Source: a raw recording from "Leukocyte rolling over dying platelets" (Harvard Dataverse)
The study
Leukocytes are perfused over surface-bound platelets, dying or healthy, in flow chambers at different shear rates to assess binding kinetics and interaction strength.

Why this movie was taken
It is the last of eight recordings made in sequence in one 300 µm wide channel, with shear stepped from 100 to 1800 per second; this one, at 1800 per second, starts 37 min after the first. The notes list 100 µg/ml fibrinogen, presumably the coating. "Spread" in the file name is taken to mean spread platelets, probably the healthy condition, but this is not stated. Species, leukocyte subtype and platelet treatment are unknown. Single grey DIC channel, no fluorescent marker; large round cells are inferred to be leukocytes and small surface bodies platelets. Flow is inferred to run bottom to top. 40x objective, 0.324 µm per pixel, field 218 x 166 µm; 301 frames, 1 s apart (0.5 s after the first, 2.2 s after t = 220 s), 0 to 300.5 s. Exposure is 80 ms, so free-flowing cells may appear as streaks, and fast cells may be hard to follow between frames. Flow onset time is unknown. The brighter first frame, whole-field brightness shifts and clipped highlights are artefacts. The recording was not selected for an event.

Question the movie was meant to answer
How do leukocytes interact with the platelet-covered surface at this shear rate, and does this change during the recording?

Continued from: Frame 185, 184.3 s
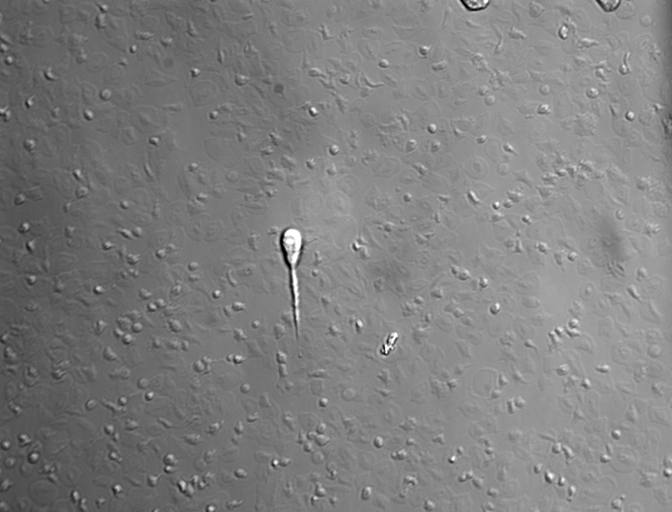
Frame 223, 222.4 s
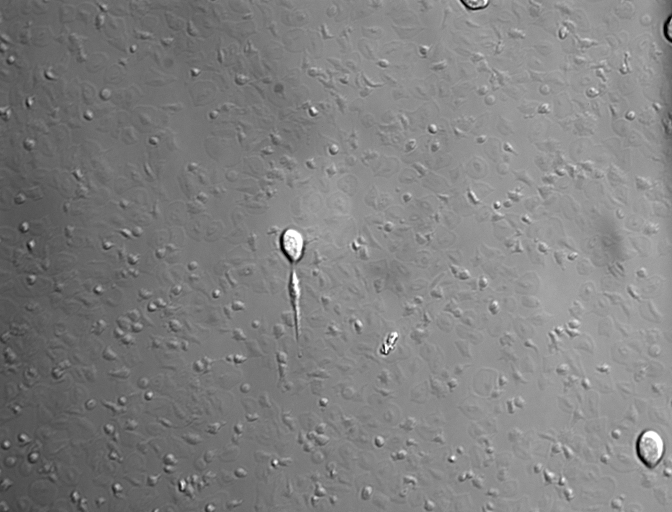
Delivery is still coming in bursts, while rolling itself continues much as before. The field fills from one rolling leukocyte to about seven, then empties to two, and likely matches average roughly 5–13 µm/s. This continues to favour variable supply over changed adhesion.

One arriving group stays together: a touching pair and a neighbour a few micrometres away close into a row across the flow, then remain in contact over the next 7 s, all averaging about 8 µm/s. Weak leukocyte–leukocyte adhesion could hold them, but converging flow paths and similar platelet bonds could too.

The long-tailed leukocyte reverses its recent shape change. Its rear narrows again, gradually from about 189 s until about 220 s, leaving a rounder body joined by a very thin neck to a spindle-shaped swelling in the tail. Anchor and body front barely move, so material is probably shifting between body and tail under cortical contraction or membrane tension, without payout. The downstream held cell stays, with no new arrest.

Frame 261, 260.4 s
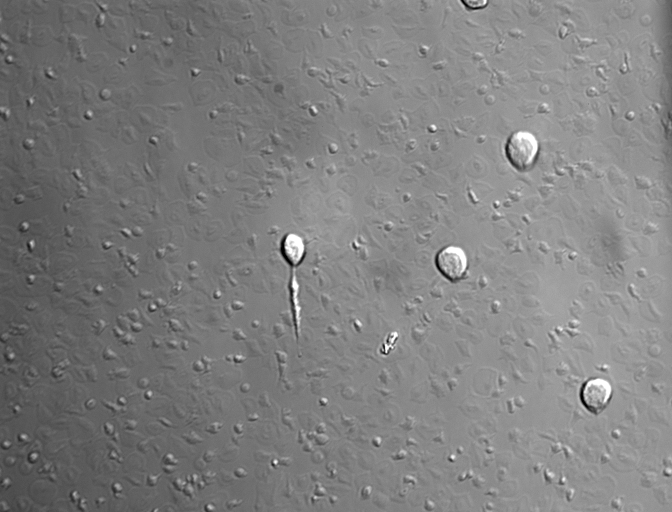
Leukocyte delivery stops for a while and then resumes, while adhesion still brakes the cells that arrive. The last well-seen roller averages about 7 and then 10 µm/s before leaving. No rolling leukocyte is visible at 241 or 247 s, but three are present by 260 s. The unchanged platelet carpet continues to favour variable supply, although failed capture upstream remains possible. One newcomer advances about 23 µm in a second and is blurred within its exposure at 254 s, suggesting a slip. It is sharp a second later, still covers 15–17 µm/s for two seconds, then brakes to about 8–11 µm/s as new bonds probably take hold. A second newcomer keeps near 17–20 µm/s, so braking is not equal in all cells.

The long-tailed leukocyte shortens slightly against the flow. Its anchor holds while its body front retreats about 1.5–2 µm upstream, mostly after 241 s, and the swelling in its tail becomes longer and more irregular. Material is probably still moving from body to tail, and cortical contraction or lower drag on a smaller body could explain the retreat. The downstream held cell stays, and no new sustained arrest is evident.

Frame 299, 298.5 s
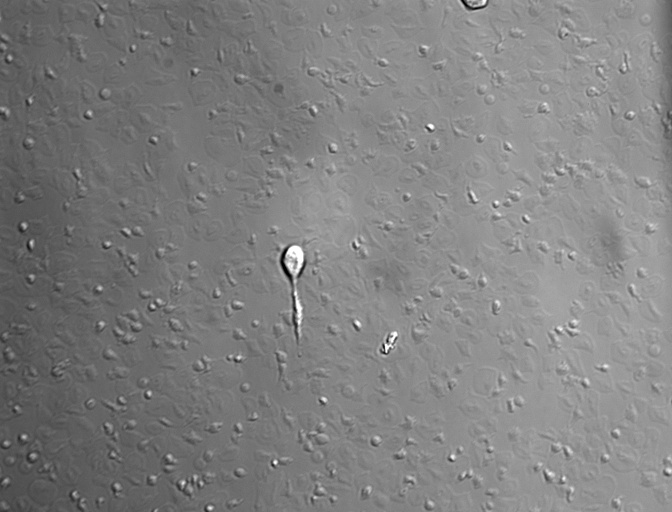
The long-tailed leukocyte is shortening upstream against the flow. Its anchor holds while body and front retreat together by about 4 µm, gradually at roughly 0.1 µm/s, and the tail shortens. The body looks no smaller, so lower drag on a shrinking body now fits less well. Cortical or tail contraction could do this, perhaps returning tail material to the body, but so could elastic recoil of a stretched tail if flow has fallen.

Delivery dwindles again. Two leukocytes leave by 266 s: one slips about 32 µm in a second, and the other rolls at 14–18 µm/s for four seconds. The third and a single newcomer average about 7–9 µm/s. At 300 per second in this channel, leukocytes roll at only about 1–2 µm/s and stay nearly round, so a large fall in flow is unlikely through about 285 s, though a modest one remains possible. After the newcomer leaves at about 285 s no rollers remain, and the platelet carpet looks unchanged. The downstream held cell stays. Across the recording, arrivals fall unevenly, but sampled leukocytes mostly roll, with no sustained new arrest seen.

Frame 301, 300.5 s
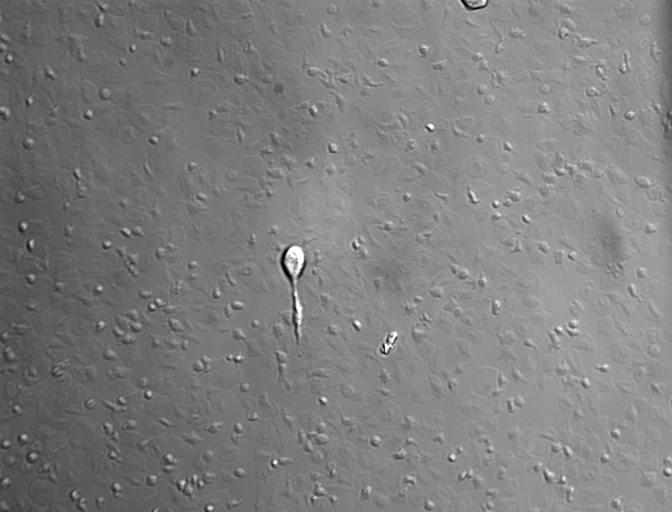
The system did not visibly change over these last 2 s. The long-tailed leukocyte keeps its anchor, neck and tail swelling, and its body front stays level with the same platelets. At 0.1 µm/s it would have retreated only about 0.2 µm, less than one camera pixel, so this interval cannot show whether shortening continues. The straight, aligned tail suggests that it still carries tension. Active contraction and elastic recoil under weaker flow remain unseparated.

No rolling leukocyte enters, and the platelets and the downstream held cell stay put. With no rollers left to report on flow or bond strength, the empty field does not itself show lost adhesion. The recording therefore ends with transient rolling as the main interaction seen at this shear and sustained holding as the exception. The clearest change is fewer arrivals, probably from reduced supply, although failed capture upstream remains possible.

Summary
Leukocytes roll over surface-bound platelets as loaded rear attachments release and new ones form. Elsewhere, P-selectin–PSGL-1 bonds do this, and a breaking rear tether lets the cell jump forward (PMC4928115), but no molecule is visible here. About 40 leukocytes are attached at 0 s, most of them teardrops tapering upstream. Most then roll, typically at 5–14 µm/s, with slips of 20 µm or more in a second followed by braking; cells often round up after a slip and taper when caught (60–65 s). Neighbours overlap, pass and separate, so contact rarely locks them together.

The population turns over within seconds. Numbers fall unevenly, to about 30 by 62 s and 5 at 94 s, recover to about 18 near 127–130 s, then drop to 7 at 146 s and no rollers after about 286 s, while the platelet carpet stays in place.

One leukocyte stays anchored by a long tail throughout. Its body moves about 8 µm downstream by 36 s, holds, changes shape repeatedly from about 80 s, and returns about 7 µm upstream by 300.5 s. A second, at the downstream edge, also stays put.

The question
The movie answers this partly. At a nominal 1800 per second, the main interaction is transient rolling, with frequent slips and recapture; sustained holding is the exception. The steps at 0–7 s and 60–70 s show this best, while 36.1 and 300.5 s show the two held cells in place.

Rolling slows modestly: cells that can be followed advance a median of about 10 µm/s before 35 s and 8 µm/s afterwards, and slips over 20 µm fall from about 8% of one-second steps to 3%. No new sustained arrest appears. The larger change is the number of arrivals (compare 0, 62.1, 146.2 and 300.5 s), which also become concentrated along one side of the field. Uneven, reduced supply fits best, but failed capture upstream remains possible, because freely flowing cells cannot be seen at this shear. In the same channel at 300 per second, the few leukocytes roll at only about 1–2 µm/s and stay nearly round, so flow probably did not collapse while rollers remained, though a modest fall is possible. Bond identity, force and platelet condition cannot be judged.

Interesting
1. The tailed leukocyte's extension is largely reversible, and material probably moves between body and tail. Its downstream creep ends at about the time rolling slows. The later return could be active cortical contraction or elastic recoil under weaker flow. I am confident of the reversal, not its cause. Myosin or actin inhibition, a membrane dye and flow-tracking beads would separate these.

2. The tail's anchor survives 300 s and passing cells, while most attachments yield within seconds. It could be an integrin-rich site, or a tether that shields its bonds from force. The persistence is certain; the mechanism is a guess. Label Mac-1, PSGL-1 and P-selectin, and block each.

3. Some close neighbours slip and brake together (40–43 s, 65–70 s), though others pass freely. Weak leukocyte–leukocyte adhesion, shared flow disturbance or patchy platelets could each explain this. I am only moderately sure it exceeds chance. Compare slip timing with randomly matched pairs, block L-selectin, and map slips against platelet positions at higher frame rates.

